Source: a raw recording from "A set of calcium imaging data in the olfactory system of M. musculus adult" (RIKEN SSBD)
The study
Two-photon GCaMP imaging in living adult mice, of olfactory sensory neurons and of mitral/tufted cell dendrites in olfactory bulb glomeruli, under controlled nasal airflow and odor presentation. Series vary airflow rate, odor, dilution, and periodic versus continuous airflow.

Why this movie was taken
It is one trial of a series in which nasal airflow is increased (rates unknown). The tissue is inferred to be mitral/tufted dendrites in glomeruli; the GCaMP variant is not recorded. Artificial sniffing runs at about one cycle per 0.6 s (inferred). Stimulus times are not recorded; an onset near 43 s is inferred from other trials of the series and may not hold here. Both panels show the same 501 x 24 µm strip (0.66 µm per pixel, enlarged 3x). Top: gray fluorescence, lightly smoothed. Bottom: dF/F against the 36-41 s mean, 4 µm blur: black no change, red +30%, yellow +80%, white +150% or more, blue -25%, cyan -50%. There are 253 frames, 0.111 s apart, each the mean of 3 scans, covering 36.0-63.9 s of a 70 s recording. Motion and bleaching are uncorrected, so either could mimic a signal change; strong responses may clip. No structures are labelled.

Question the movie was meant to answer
Does fluorescence in this strip change when nasal airflow is increased, and if so where, when and in which direction, and does it follow the sniff cycle?

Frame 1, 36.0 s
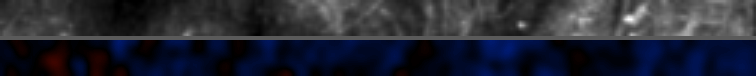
The tissue is probably the glomerular layer of the olfactory bulb, where mitral and tufted cells branch their apical dendrites into tufts and collect glutamate from sensory axons that share one odorant receptor. Those tufts carry GCaMP, which brightens as calcium enters through voltage-gated channels and NMDA receptors, so the signal reports dendritic excitation, smoothed by the sensor's slow kinetics. Periglomerular and short-axon cells inhibit the same tufts and can push calcium below its resting level. Work elsewhere shows that many sensory neurons respond to air pressure as well as odor, through the cAMP cascade, so stronger airflow alone may excite some glomeruli, while recruited inhibition quiets others.

The circuit now appears to be near its resting state, before the inferred airflow step. Fine bright processes and diffuse neuropil, separated by darker gaps, fit dendritic tufts in several neighbouring glomeruli, though their borders cannot be drawn here. Most of the neuropil sits slightly below its own 36-41 s average, and one small territory near the dim end sits modestly above. The broad dip may be one phase of sniff-locked or spontaneous activity, or a slight focus shift; one frame cannot tell. No strong response is present.

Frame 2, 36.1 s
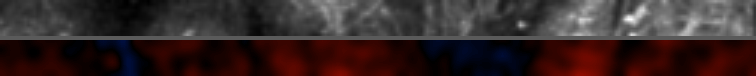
Most of the neuropil has swung from slightly below to modestly above its resting average within 0.11 s, to about +5 to +10% across each raised territory and +18% at the brightest spots. The rise spans several probable glomeruli, strongest in the bright tuft territory toward the brighter end of the strip, while a neighbouring patch of dendrites and a narrow band beside the dim gap stay near or just below average. The small territory that was raised before is now only weakly so.

One reading is that tuft calcium follows the artificial sniff: each inhalation would drive sensory axons of many glomeruli together, with phase differing between glomeruli. The fine processes stay in register to a fraction of a micrometre and keep their pattern, so sideways slip explains little, but a brief pulse- or breathing-driven focus change is not excluded. A repeat every five to six frames would favour a link to the sniff cycle, though sniff-locked movement could repeat too. This is baseline fluctuation, not evidence of an airflow response.

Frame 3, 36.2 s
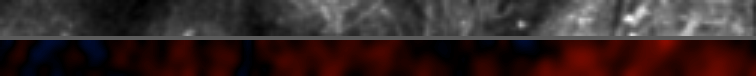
The tufts toward the brighter end of the strip hold their calcium modestly above average for a second frame, and the rise now reaches more evenly across the neuropil on the far side of the dark cleft, at about +8% on average. A signal that lasts this long fits GCaMP, which outlives a brief burst of sensory input, so one inhalation could still be echoing here. The bright processes beside the cleft stay in register, which argues against sideways slip but not against a lasting change of focus.

The neighbouring dendrites that were below average have returned close to rest. If that dip was real, it may have been brief periglomerular inhibition or a later sniff phase in that glomerulus. The middle tufts have barely changed, and small patches at the dim end now sit below average, where few photons make such flicker unreliable. This remains resting variation, too short to show a sniff rhythm.

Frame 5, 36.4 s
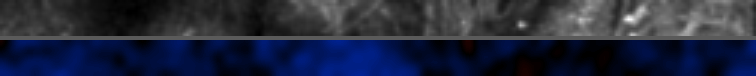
Calcium in the tufts appears to fall back across the whole strip, from modestly above average to slightly below it within 0.22 s. The tufts in the middle and the dim-end neuropil drop first, while those toward the brighter end stay raised one frame longer before sinking to or just under rest. The middle tufts go lowest, to roughly -10%, and only a few specks of neuropil stay at or above average.

The staggered fall could mean glomeruli leave the inhaled burst at different sniff phases, with periglomerular inhibition probably helping to end it. The sensor must follow within a few tenths of a second, but so small a swing needs only a modest change in calcium, and a raised signal lasting two or three frames still fits GCaMP's persistence. Fine processes hold their place and pattern, and a small bright body near the dim end fades along with its surroundings, as either falling calcium or a slight focus change would produce. The low states lie about 0.4 s apart, too few to establish a rhythm.

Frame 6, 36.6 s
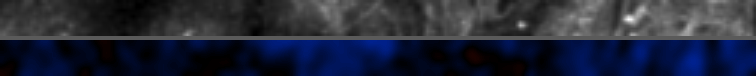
Calcium in the tufts on both sides of the dark cleft, toward the brighter end, has now sunk further, from near rest to about -6 to -8%. The dim-end neuropil has meanwhile climbed back close to its average. Part of the middle tuft territory stays low, though its low area has shrunk, and the dendrites between it and the cleft remain around rest with a few specks just above. The low state therefore reaches the brighter end later than the middle and dim end, as the staggered fall suggested.

Glomeruli with different sniff phases could produce this lag, with each tuft losing excitatory drive, and perhaps receiving periglomerular inhibition, at its own time. A tilting tissue plane could also dim one end while the other recovers, but the fine processes beside the cleft keep both their place and their pattern, which gives movement little support. The first broad rise began about 0.5 s ago, so sniff-locking predicts another rise within the next frame or two.

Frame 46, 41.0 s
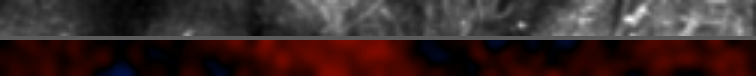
The tufts are still in their resting state after about four more seconds: calcium swings above and below average without building up, and the same processes sit at much the same brightness and place. In the latest cycle, most tufts sank to about -5 to -10% and then rose again, leaving the middle tufts at roughly +11% now. High states recur every 0.60 s, matching the inferred sniff period, and sensory axon input elsewhere locks tightly to sniffing [PMC7378796].

The middle and dim-end neuropil recovered about one frame before the tufts beside and beyond the dark cleft, and averaged over these cycles the middle leads those tufts by about 50 ms. Different glomeruli may therefore receive their sensory axon input at different sniff phases, with periglomerular inhibition perhaps shaping the troughs. Sniff-locked movement is now a weaker explanation: neuropil swings by up to about 14% each way, yet two compact bright bodies near the cleft swing by only about 3%, and the tissue shows no sniff-locked shift above about 0.1 µm. No airflow response is evident yet; a real one should outlast or outgrow this cycle.

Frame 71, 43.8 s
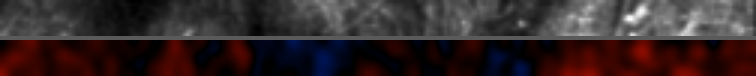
The tufts on both sides of the dark cleft gain calcium abruptly, from slightly below rest to about +8% in one frame, with spots near +18%, and the dim-end neuropil rises to about +5 to +7%. The middle tufts climb only from their trough of about -9% to just below rest. Although the inferred airflow step would be about 0.8 s old, the rise is no larger than the resting swings, so size alone does not make it a response.

Its timing is unusual. Through the resting cycles the middle tufts led those by the cleft by about 50 ms, and at this point in each of the previous twelve sniffs the cleft tufts were still at about -2 to -12%. Now they are above rest and ahead of the middle. Extra sensory axon input, as stronger airflow could supply, would lift them out of turn in this way. The bright processes stay in place, but a sudden focus change remains possible on one frame. If airflow is driving these tufts, their calcium should stay high through the next trough.

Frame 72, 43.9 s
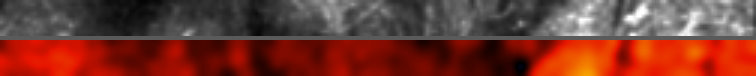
The tufts beside and beyond the dark cleft now fire well beyond their resting rhythm: their calcium jumps from about +8% to roughly +35 to +40% in one frame, and to about +55% in the strongest part. The dim-end neuropil also climbs, to about +30% at its far end and half that nearer the middle tufts, and the dendrites between the middle tufts and the cleft reach about +10%, just past their usual range. The middle tufts swing from just below rest to around +15%, slightly above their resting peaks. This is the first change larger than the sniff-locked swings, so the smaller out-of-turn rise one frame earlier was probably its start.

The strongest rise stops at an oblique edge that matches the border of the bright tuft territory, and a compact bright body just outside stays near rest. That fits one or more glomeruli being driven harder than their neighbours, as expected if receptor types differ in sensitivity to airflow. Sensory axons probably release glutamate in a tighter, stronger burst, amplified by external tufted cells. The same processes brighten in place, so sideways slip is unlikely, but a focus change is not excluded until the rise outlasts a cycle.

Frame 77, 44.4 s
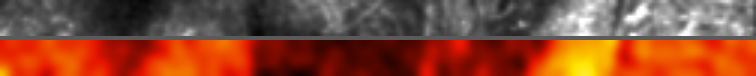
The tufts beside and beyond the dark cleft now hold a sustained calcium rise, with the sniff rhythm riding on top. Beside the cleft they average about +67%, ease to roughly +54% by 44.3 s, then climb again; beyond it they fall further, from about +57% to +34%, before recovering. Staying high through a trough passes the earlier test, and a compact bright body between the responding territories stays at its resting level, so a focus swing is unlikely. Each inhalation probably adds glutamate before calcium from the last has cleared.

The dim-end neuropil next to the middle tufts has joined in, building to about +40% and barely dipping, and the dendrites between the middle tufts and the cleft hold about +20%. Across a steep border, the middle tufts peak near +22%, about twice their usual sniff peak, fall back close to rest by 44.3 s and only begin to recover. Such different courses in neighbours suggest separate glomeruli with unequal airflow sensitivity. Weak sensory input or stronger periglomerular inhibition could keep the middle tufts low; the movie cannot separate these.

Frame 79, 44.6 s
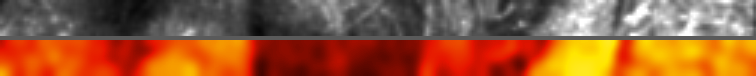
A second sniff-locked rise now adds to the sustained response, about 0.6 s after the first steep one. The tufts beside the dark cleft climb to their highest level so far, about +73% on average, while those beyond it go from roughly +45% to +60%, mostly in one frame. The dim-end neuropil next to the middle tufts passes +50%. Fresh glutamate from sensory axons is probably arriving before earlier calcium has cleared.

The dendrites between the middle tufts and the cleft, raised since the first steep rise, build further, over two frames from about +20% to +30%. A less excited rim still separates them from the bright tufts, so light spilling from those tufts is unlikely to be the whole cause. They may belong to a less airflow-sensitive glomerulus, or receive slower excitation through external tufted cells.

The middle tufts reach only about +20% at 44.5 s and are already falling, so they mainly follow the sniff with little build-up. Weak input or periglomerular inhibition could explain this.

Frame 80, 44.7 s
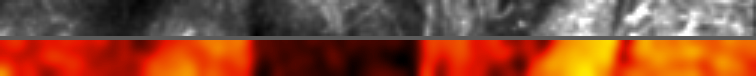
The middle tufts lose much of their sniff-locked calcium rise, dropping from roughly +16% to +7% in one frame, with parts near rest. The excited tufts keep most of theirs: those beside the dark cleft ease to about +65%, those beyond it to just above +50%, and the dim-end neuropil falls by 8 to 12 points. The dendrites between the middle tufts and the cleft hold near +30%, so their response outlasts the peak in their neighbours.

The falls are of broadly similar size, so one shared sniff rhythm rides on very different sustained levels. In the excited glomeruli, sensory axons probably keep releasing glutamate; in the middle tufts weak input, or periglomerular inhibition, leaves little to accumulate.

The borders of the middle territory fit a real glomerulus: they lie in darker gaps, slant in opposite directions, and enclose tufts about 110 µm across. The median effective diameter in mouse is about 78 µm, with irregular shapes [PMC12686850]. Such a wide stretch could be one large glomerulus, or two that share similar input.

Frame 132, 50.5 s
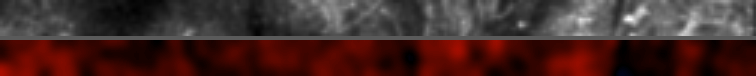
The airflow response has largely subsided: it fell to half within about two seconds, then settled at a small residue in some tufts. Averaged over sniffs, those beside the dark cleft fell from about +60% to +25% by 47 s and have held near +15% since 48-49 s, swinging between about +5 and +25%. Those beyond it now swing around rest, between roughly +10% and -4%. The dim-end neuropil is a little above its average. The dendrites between the middle tufts and the cleft peaked last, near +38% at 45.3-45.9 s, and fell more slowly. The same processes dim in place, so the earlier rise was probably calcium and not a lasting focus shift.

The sniff-paced swing continues without a change of period, and the middle tufts are back in their usual range. Either the airflow was lowered again, or the glomeruli adapted: sensory cilia desensitise through calcium-calmodulin, and periglomerular inhibition curbs axonal glutamate release. After long odor exposure, reduced glomerular responses trace mainly to adaptation in the sensory neurons [PMC4585128]. Without stimulus times these cannot be separated here.

Recovery is uneven. The in-between dendrites stay above rest through the trough, while the tufts beyond the cleft, initially stronger, dip just below it, perhaps from stronger inhibition there, though local movement could contribute.

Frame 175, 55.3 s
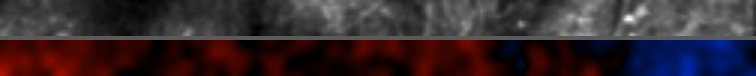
The tufts beyond the dark cleft have slipped slightly below rest: over the latest sniff cycle they run from about -1% to -11%, whereas at 50.5 s they still swung around it. Just across the cleft, the tufts that responded most keep a small residue of their response. It held near +11 to +15% for several seconds, with sniff peaks of about +20%, and is now weakening, from a peak of about +17% to rest or just below.

Reduced sensory axon release after desensitisation, or lasting inhibition by periglomerular and short-axon cells, could hold the far tufts down. Uniform bleaching fits poorly, because the middle tufts still average zero; slight tissue movement remains possible, since the processes have shifted by a fraction of a micrometre.

The middle and dim-end territories keep their usual range. The middle falls to about -7% while the in-between dendrites are still near +10%, because those dendrites keep some of their response and also peak later in the sniff. The middle tufts still lead those by the cleft by about 50 ms, as they did at rest, which suits a separate glomerulus with its own sniff phase.

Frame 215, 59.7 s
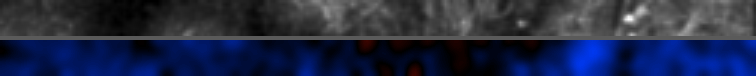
Calcium signal has dropped below rest along the whole strip, ending the residue of the response. The fall took one to two seconds around 56-57 s: the tufts beside the dark cleft went from about +11% to -14%, the dim-end neuropil and the in-between dendrites by about 12 points each, and even the middle tufts, which had barely responded, from their resting average to -11%. The tufts beside the cleft now stay at about -6 to -15% through a whole sniff cycle, and those beyond it at -10 to -19%. A return to weaker airflow could cause this if it removed excitation while inhibition outlasted it; desensitised sensory axons could add to it.

Because the least responsive territory fell too, a shared cause is also likely. The processes have shifted by about half a micrometre along the strip's short axis, and a thick process beyond the cleft has faded, so tissue movement or focus probably contributes. Bleaching is too gradual for so quick a drop. The middle tufts have since partly recovered, swinging from about -15% to +2%, at close to their resting amplitude, whereas the swing beside the cleft has shrunk to about half.

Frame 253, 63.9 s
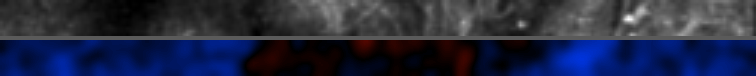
Most tufts stay in the late, lowered state to the end of the recording: those beside the dark cleft, once the strongest responders, remain at about -11 to -18% through another sniff cycle. The tufts beyond the cleft fall to roughly -19%, then climb to -7% by 63.8 s, so their sniff-paced swing survives, reduced, around a lowered mean. Lasting inhibition or desensitised sensory axons could lower it, but the dim-end neuropil also stays at about -10%, so focus drift remains possible; bleaching alone would not have started so abruptly.

The middle tufts swing from about -9% to +8%, most of it in two frames, which is their resting range. Their average has risen steadily from about -12% at 57 s to nearly zero, while the other territories have not followed. This recovery argues against progressive bleaching. The middle tufts still lead those around the cleft by about 40 ms, and the 0.60 s rhythm has kept its timing throughout, so the sniff phases have held.

Overall, the movie supports a local, transient calcium rise starting near 43.8 s, with sniff-paced modulation throughout; its link to airflow remains inferred.

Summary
Sensory axons probably excite mitral and tufted dendrites in glomeruli at each artificial inhalation. Calcium entry then brightens GCaMP, while periglomerular cells restrain axon and tuft. From 36 to 43.7 s the tufts stayed near rest, with swings of up to about 10% each way every 0.60 s. These are probably mostly calcium: two compact bright bodies hardly swing, and the tissue shows little sniff-locked movement. At 43.8–43.9 s, tufts on both sides of the dark cleft brightened sharply. Those beside it averaged about +73% by 44.6 s, and those beyond it about +60%. The dim-end neuropil reached about +50%. The dendrites between the middle tufts and the cleft built more slowly, to +38% at 45.3–45.9 s. The middle tufts only doubled their sniff peak, to about +22%, and were back in their usual range within about two seconds.

The response halved by about 46.5 s. Beside the cleft it settled by 48–49 s to a sniff-paced residue averaging about +15%, which faded to about +7% by 55 s; beyond the cleft it returned to rest. Around 56–57 s, signal fell below rest in every territory within one to two seconds. Only the middle tufts recovered, to nearly zero by 63.9 s. Adaptation probably explains the early decay; the later drop needs another cause.

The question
Partly. Fluorescence clearly changes: it rises at 43.8–43.9 s, most strongly around the dark cleft, strongly too in the dim-end neuropil, and only slightly and briefly in the middle tufts (frames 43.9–44.7 s). It outlasts several sniff cycles, is weak by 50.5 s and becomes a decrease along the strip after about 56 s (59.7 s), which persists to 63.9 s outside the middle tufts. The 0.60 s swings run before, during and after the rise and keep their timing to within a few tens of milliseconds for 28 s, as an external pacemaker would. No sniff trace was recorded, so locking is strongly suggested but not proven. The onset is close to the inferred 43 s step, but without stimulus times or a constant-airflow control, airflow remains the likely cause, not a demonstrated one.

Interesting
1. *Strip-wide drop.* Around 56–57 s, calcium signal falls by about 12–25 points, even in the middle tufts that barely responded. Bleaching is too gradual. Airflow ending, with outlasting inhibition or desensitised axons, could do it, but a tissue shift of about half a micrometre accompanies the drop, so its cause is uncertain. Logging airflow, varying its duration, blocking GABA receptors and adding a calcium-insensitive red marker would test this.

2. *Early peak, then a sniff-paced plateau.* After the peak, swings beside the cleft run from about +5% to +25%, about one and a half times their resting size, while swings in the middle and beyond the cleft are unchanged. Adapted axons may still follow each inhalation more strongly there. I am moderately confident. Imaging axons and tufts together, under periodic and continuous airflow, would separate sensory adaptation from bulb inhibition.

3. *Unequal recruitment, fixed timing.* The middle tufts have among the largest resting sniff swings yet barely respond, and they lead the tufts by the cleft by about 40–55 ms before, during and after the plateau. Their slanting borders lie in dark gaps, which suits a separate glomerulus, or two alike, better than a scan seam. Elsewhere about half of glomeruli show airflow responses in their sensory axons, with amplitudes that vary between glomeruli [PMC13116878], and losing the cyclic-nucleotide-gated channel abolishes the sensory neurons' mechanosensitivity [PMC12506969]. Confidence is moderate. Mapping glomeruli with odors, repeating airflow steps and silencing that channel would test it.

